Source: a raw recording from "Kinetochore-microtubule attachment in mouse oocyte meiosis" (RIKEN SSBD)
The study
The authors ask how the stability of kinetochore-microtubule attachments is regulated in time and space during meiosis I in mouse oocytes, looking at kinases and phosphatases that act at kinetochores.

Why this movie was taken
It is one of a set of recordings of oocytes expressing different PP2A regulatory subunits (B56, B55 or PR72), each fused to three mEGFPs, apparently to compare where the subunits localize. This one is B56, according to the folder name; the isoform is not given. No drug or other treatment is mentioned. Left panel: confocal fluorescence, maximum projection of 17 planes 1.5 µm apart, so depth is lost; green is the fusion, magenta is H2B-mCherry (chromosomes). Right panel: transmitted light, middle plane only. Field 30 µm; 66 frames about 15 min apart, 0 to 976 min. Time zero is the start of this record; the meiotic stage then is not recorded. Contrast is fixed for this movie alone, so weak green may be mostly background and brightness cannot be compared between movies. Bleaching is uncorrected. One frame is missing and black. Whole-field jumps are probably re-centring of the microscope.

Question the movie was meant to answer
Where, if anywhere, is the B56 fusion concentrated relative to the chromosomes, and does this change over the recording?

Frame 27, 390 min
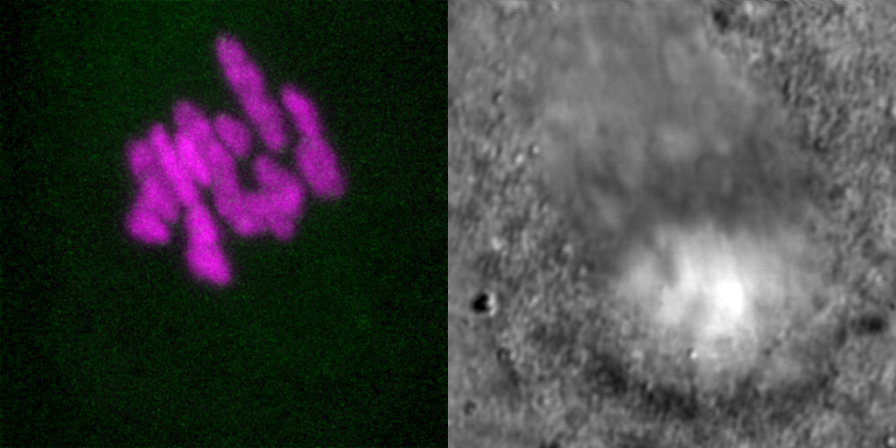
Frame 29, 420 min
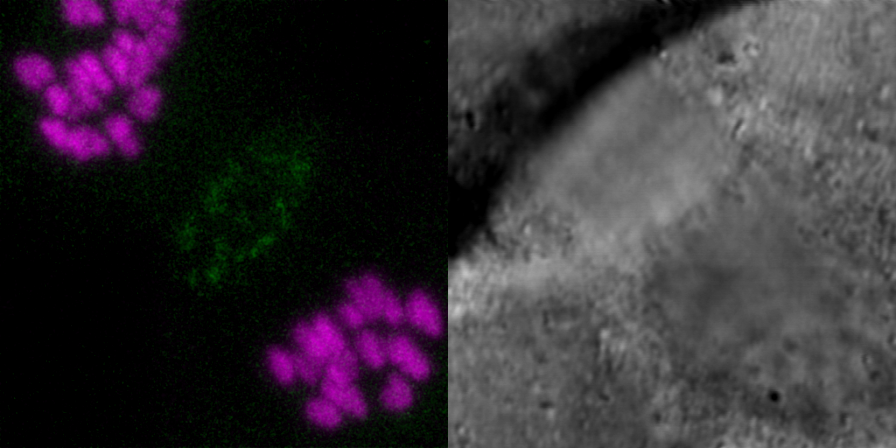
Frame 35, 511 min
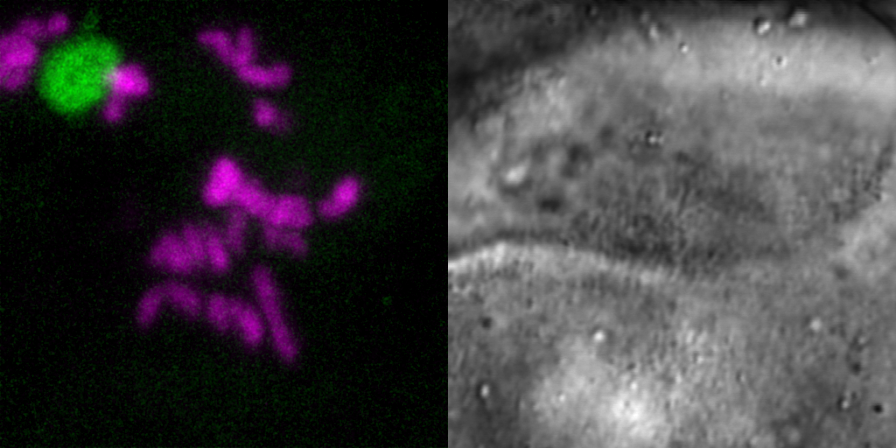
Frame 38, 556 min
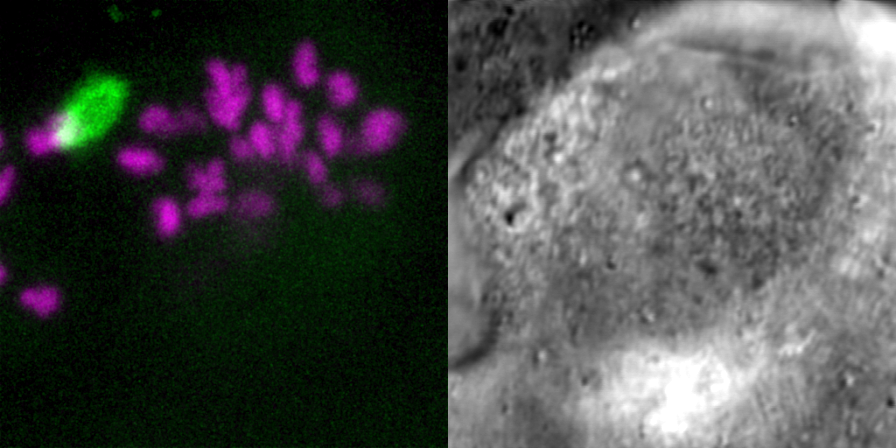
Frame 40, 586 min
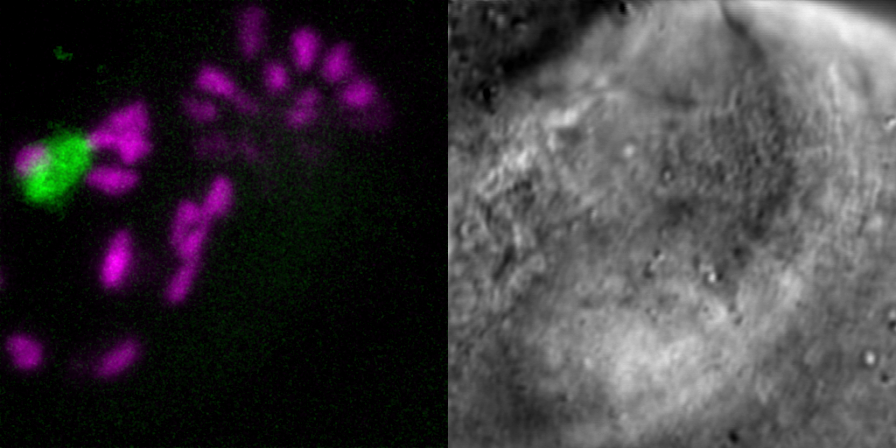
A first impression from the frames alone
The B56 fusion first appears at the anaphase midzone as a broken hollow ring, then becomes a dense disc within one interval. Seen: at 420 min B56 strands outline an oval about 11-12 µm long across the spindle axis, with a weak centre. At 435 min the signal is a very bright bar about 6 by 2 µm. Inference: a hollow start suggests that B56 loads on the outermost midzone bundles, or on the membrane-facing rim, before the furrow closes. It may inherit the hollow shape of the earlier ring-like chromosome belt. The movie does not show whether the later brightness is new recruitment or the same molecules squeezed into a smaller volume. Docking on midzone proteins such as KIF4A is known from mitotic cells, but a hollow PP2A-B56 ring in oocyte anaphase is not explained by the background.

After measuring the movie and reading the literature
B56 phosphatase gathers between separating oocyte chromosomes
As a mouse egg cell splits its chromosomes, a tagged phosphatase subunit gathers halfway between the two sets (4 of 4 oocytes with this tag end with such a spot), but an early weak-centred oval was seen in only one frame of one oocyte and in neither of the two others where it could be looked for.

What went against the reader's idea comes first. The hollow start was seen in one frame of one oocyte. In two others where an early midzone can be examined it is absent: L25 is filled (core-to-rim 1.00 and 0.97) and L24 shows a diffuse band. The decisive tests, the z-stack and minute-scale imaging with microtubule and membrane markers, cannot be run here.

What is solid is simpler. As chromosomes separate, tagged B56 gathers between the sets and becomes a compact body; 4 of 4 B56 oocytes do this, dimly in L24. In this oocyte, at 420 min, it is a faint oval of about 11.5 x 6.5 um across the spindle; at 435 min a bright body of about 7.2 x 4 um. Red signal in the oval is near zero, so it is not chromosome light.

The oval's weak centre is probably real in that frame. Core-to-rim is 0.59, 11 of 12 sectors exceed the core, and correcting for clipped pixels leaves 0.65. Simulated filled discs give p < 0.001 at the closest matching patch size but 0.02-0.04 for coarse patches, a block permutation gives 0.07, and two loose masks remove the effect. A ring is not established: along the spindle axis there are two peaks about 5 um apart, and across it one side is weak. Two parallel bands, like the paired PRC1 discs in mouse midbodies (PMC10654508), fit about as well as a tilted ring.

Projection tends to fill holes, so it is unlikely to have made this one, but it hides the third dimension and distorts brightness. The apparent 2.5-3.4 times rise between frames mixes thinning, saturation and perhaps recruitment. In L25 the projected sum shows no net rise while the area collapses.

The mechanism is untested. Binding to midzone bundles, gathered by the furrow, is inference from place, timing and known biology; outer bundles, membrane rim and inheritance from the chromosome belt have no test here. The four B56 movies may not be strict replicates, since only two show kinetochore dots.

The readable part of the source mentions only kinetochores; the paper could not be opened. The nearest result I opened is B56 on the central spindle of worm oocytes in meiosis I (PMC7787666). What remains new is the mouse oocyte case, found in no paper I could read, and a one-frame lead on shape. It is modest: known behaviour in a new cell type.

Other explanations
1. Two parallel bands or plates either side of the midplane, not a ring: about 0.4. For: axial peaks at -2 and +3 um, trough 8.0; one side of the transverse rim is weak; PRC1 forms two discs in mouse telophase (PMC10654508). Against: oval ends also carry signal (10.9 at the midplane, 3-5.5 um out).
2. Tilted annulus of peripheral bundles: about 0.3. For: 11 of 12 sectors above the core. Against: one gap, lopsided, 0 of 2 elsewhere.
3. Filled but patchy midzone, hole by chance: about 0.25. For: single frame chosen afterwards, p 0.02-0.07 in the coarser tests, loose masks remove it, L25 filled. Against: p < 0.001 at the best matching patch scale.
4. Membrane or furrow rim: about 0.05; no marker, no clear furrow at the oval.
(1-4 compete for the frame 29 shape.)
5. Clipping, bleed-through, splice or autofluorescence: under 0.03. Clipping-corrected core/rim 0.65; added clipping on L25 leaves frame 29 at 0.97 or more, though it takes frame 30 to 0.82.
6. New recruitment 420-435 min (separate question): about 0.5. L11's apparent 2.5-3.4 times rise is confounded; in L25 the sum went 175,000, 70,000, 142,000 with no net rise.
7. Inherited chromosome-belt shape: about 0.1, untested.

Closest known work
Nearest opened: PMC7787666, C. elegans oocytes, meiosis I: B56 subunits and the PP2A scaffold are on the anaphase central spindle, dependent on BUB-1. Same: B56 at the meiotic midzone. Differs: worm; no weak-centred oval in passages read. Left as new: mouse oocyte, and the one-frame oval.
PMC10654508 (opened): mouse oocyte MKLP1, PRC1, MKLP2 on the anaphase I midzone, then midbody; PRC1 as two discs in early telophase, MKLP1 cap. Same cell and structure; not B56 in passages read.
PMC7108865 (opened): cites Bastos 2014 for KIF4A-PP2A-B56 at the mitotic central spindle; Bastos was not found.
PMC7072534 (opened): review of PP2A-B56 in mouse oocyte meiosis I; no midzone localisation in passages read.
PMC6398977 (opened): B56 isoforms at centromere or kinetochore; midzone only as a reference title.
PMC8500333 (abstract): central spindle compaction in human mitosis.
PMC3841192 (abstract): ring-shaped katanin p60 in telophase, rat cells.

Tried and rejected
- General hollow-then-disc sequence: rejected on present data, 0 of 2 others.
- My first statement that L24 was untestable: wrong. At frame 28 its midzone is in the field and gives a diffuse band (midzone 11.9, flank 7.0) with no clear trough across it (10.3-14.0). It may be slightly earlier (20.5 versus 25.5 um).
- Clipping as the cause of the hole: rejected.
- Recruitment from the projected sum: not interpretable (projection, saturation, mask choice).
- L19's C-shaped bodies: not counted, late and only a few um across.
- B55 and PR72 as clean negatives: rejected, field moves away.
- Strict replication: L11 and L19 show no clear kinetochore dots in meiosis I, L24 and L25 do, so isoform or expression may differ.
- L25 weakness: frame 29 is dim and large (13 x 16 um) and its view is roughly end-on by inference.

